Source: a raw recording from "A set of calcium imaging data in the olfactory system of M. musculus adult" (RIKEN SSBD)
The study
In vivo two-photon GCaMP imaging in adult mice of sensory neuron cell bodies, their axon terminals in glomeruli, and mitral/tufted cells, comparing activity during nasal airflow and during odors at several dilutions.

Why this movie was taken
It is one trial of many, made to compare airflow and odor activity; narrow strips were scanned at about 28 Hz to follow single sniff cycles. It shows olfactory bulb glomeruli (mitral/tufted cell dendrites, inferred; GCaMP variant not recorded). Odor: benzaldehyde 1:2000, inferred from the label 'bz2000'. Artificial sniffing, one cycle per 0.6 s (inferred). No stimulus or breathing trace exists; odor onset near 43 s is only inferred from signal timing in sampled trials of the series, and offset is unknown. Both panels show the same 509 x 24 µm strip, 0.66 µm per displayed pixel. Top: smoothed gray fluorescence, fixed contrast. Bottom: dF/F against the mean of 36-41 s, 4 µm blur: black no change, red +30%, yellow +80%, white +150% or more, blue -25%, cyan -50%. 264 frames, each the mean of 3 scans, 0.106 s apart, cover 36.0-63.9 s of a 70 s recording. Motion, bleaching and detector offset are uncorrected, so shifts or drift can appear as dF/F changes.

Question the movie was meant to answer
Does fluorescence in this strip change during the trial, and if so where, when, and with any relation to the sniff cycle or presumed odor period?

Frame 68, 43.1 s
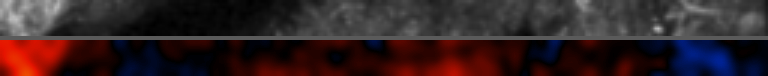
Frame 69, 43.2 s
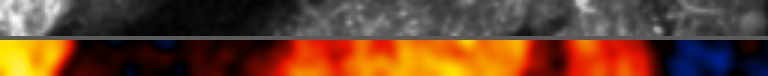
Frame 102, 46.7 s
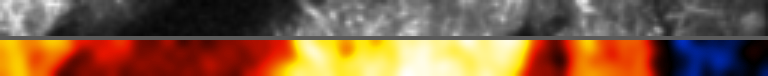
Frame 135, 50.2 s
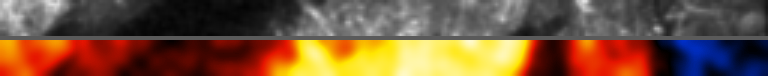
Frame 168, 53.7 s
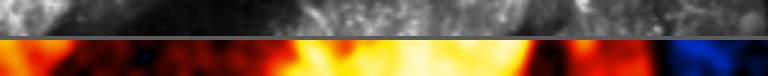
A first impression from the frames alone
Two neighbouring territories mirror each other in sign during and after the odor-like response. Frames: the third territory is above reference and the fine dendrites below it until about 55 s. At 55.3-55.9 s the third territory falls through reference while the fine dendrites recover; afterwards one stays 8-15% low and the other beats above reference, with a sharp border. The fine dendrites recover while the bright end and central zone still pulse, so their release coincides best with the third territory going silent. Inference: local reciprocal inhibition between adjacent glomeruli. Against it, the third territory fades to about 15-34% during odor without releasing its neighbour, and its isolated 42.3 s burst is followed by a normal fine-dendrite crest.

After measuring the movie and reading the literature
Neighbouring glomeruli change oppositely but not as partners
In one trial, a patch of mouse olfactory bulb dimmed and lost its sniff-locked beat while its neighbour lit up during a presumed odor, and the two swapped afterwards, but most of the dimming ignored how active that neighbour was, so shared odor timing explains the pattern as well.

The test that would decide this, repeat trials or manipulation of one glomerulus, cannot be run: one trial was available and stimulus times are inferred.

What is seen. Plain-air sniffs make the fine-dendrite territory beat at about 1.66 Hz (7.6% of baseline). At the presumed odor onset near 43.1 s it dims to -12 to -16% and almost stops beating (1.3%). This holds in 21 of 21 cycles, each crest lying below all 12 earlier crests. The crest returns at 55.95 s, and over about five seconds the beat grows to 11.5% on a raised baseline. The adjacent third territory jumps to about +200%, fades to about +30%, crosses zero near 55.4 s and stays at -15 to -22% without a beat. In 14 of 14 later cycles the signs are swapped. Averaging, smoothing or contrast could not make neighbours move in opposite directions; clipping and shift are negligible in the fine dendrites.

Whether the two are partners is another matter. While the third falls from above +100% to +15-30%, the fine dendrites barely change: -12% to -15% raw, -18.6% to -18.2% after subtracting scattered light. Doubling that correction leaves a small graded part, about 4 of 25 points, so a weak coupling is not excluded; the decaying centre and left zones would produce the same slope. The third is the weakest anticorrelate of four excited territories (-0.66 against -0.70, -0.74, -0.79). A dim patch some 340 um away undershoots when the third does. The third's one isolated burst, +19% at 42.3 s, leaves the next fine crest ordinary, but one brief burst is weak evidence. Post-odor cycle correlations change sign with alignment.

The simplest account is common timing: one airflow-driven territory suppressed for as long as the odor lasts, beside an excited one that adapts and undershoots. The cause of the suppression is untested. Broad inhibition among glomeruli or loss of sensory input would fit; a saturated link from the third territory remains possible at low probability.

Odor-suppressed glomeruli among excited ones, without evident clustering, are already reported (PMC11908152, opened). Suppressed mitral/tufted signals nearly always accompany reduced glutamate input (PMC8059884), and mapped lateral inhibition comes from a few scattered glomeruli without preference for near ones (PMC6367436). What is left as new is one example of a sniff beat lost and regained. The source paper was not accessible.

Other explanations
1. Reciprocal inhibition specific to the pair (about 5%). For: adjacency; opposite signs in 21 of 21 odor and 14 of 14 later cycles; swap within about 0.5 s; a small negative slope after the stronger scatter correction. Against: most of the depth does not follow the third; 3 of 3 other excited territories anticorrelate more strongly; after the odor the third stays flat near -20% while fine climbs for seconds.
2. Saturated, threshold-like inhibition from the third (about 8%). For: fits depth independence and release when the third falls below zero. Against: the +19% burst at 42.3 s did not suppress, though suppression was full at +15-30% late in the odor. That is one brief burst, so weak evidence.
3. Broad inhibition from centre/left (inside the best explanation). For: strongest whole-movie anticorrelation (-0.79, -0.74); post-odor levels fall as fine rises (r -0.63, -0.49). Against: both are still +30-50% when fine resumes.
4. Loss of afferent drive by odor inhibition of receptors (inside the best explanation). For: fits a depth that ignores neighbours. No input was imaged here.
5. Imaging artefact for the swap itself (about 4%). The 3-scan mean, smoothing, fixed contrast and baseline division cannot reverse sign between neighbours or abolish a beat; fine is never clipped (0%), the third at most 2% of pixels; shift is below 1 displayed px; the dark area brightens. Slow drift could add to the late overshoot, since the x 742-764 body also rises to +6-7%.

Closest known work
Nearest: PMC11908152 (opened): mitral/tufted glomeruli suppressed by odor lie among excited ones; suppression scales with mean excitation across concentrations (18 of 27 preparation-odor pairings); no evident clustering. Same: mixed signs in one field. Differs: awake, across concentrations, not within one trial, no airflow beat. Left as new here: only one example of a sniff-beating territory losing and regaining its beat beside an excited one.
PMC8059884 (passages): suppressive mitral/tufted calcium responses are nearly always accompanied by reduced glutamate input, little evidence for lateral inhibition. Differs: input and output imaged together.
PMC6367436 (passages): optogenetic mapping; inhibition from a few scattered glomeruli, constant to 1 mm. It does not favour the nearest neighbour as source. Differs: spikes.
PMC6597857 (passages): artificial inhalation; odor and clean-air suppression, easier to detect with high baseline activity. Differs: slower inhalation.
PMC7335155 (passages): inhibitory odor responses in sensory neurons and glomeruli; supports an afferent route.
PMC3610170 (passages): apparent odor-offset responses can follow sniff bursts; here sniffing is inferred to be artificial.

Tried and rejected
Tests not possible: repeat trials, other odors or dilutions, input imaging, perturbation.
Post-odor cycle-difference correlation third vs fine: -0.59 at one alignment but +0.22, -0.61, -0.16, +0.20 at four others; alignment-dependent, so not used. In the same test patch2 reached +0.72 (p 0.02) and centre -0.64 (p 0.05), each at one of four alignments, uncorrected.
Slow post-odor correlation third vs fine +0.54, opposite to a mirror.
Lagged fast correlation third vs fine only reproduces the sniff period; no lag is informative.
Injected coupling: gain 0.05 turns the raw r from +0.54 to -0.77. This sensitivity does not allow for scattered light; the scatter correction weakens it, so I withdrew 'no coupling'.
Neighbouring control areas rise with the third (slope: x 655-668 0.116, x 732-742 0.063, x 742-764 0.039, fine 0.019), so some spill or shared decay is likely.
Within 42.9-57 s alone, correlations with fine are weak everywhere (third -0.13 to -0.21, centre about -0.4, left -0.09 to -0.11), so left is not a better partner in that window.
Motion, clipping and repeated-frame checks found nothing that explains the swap.

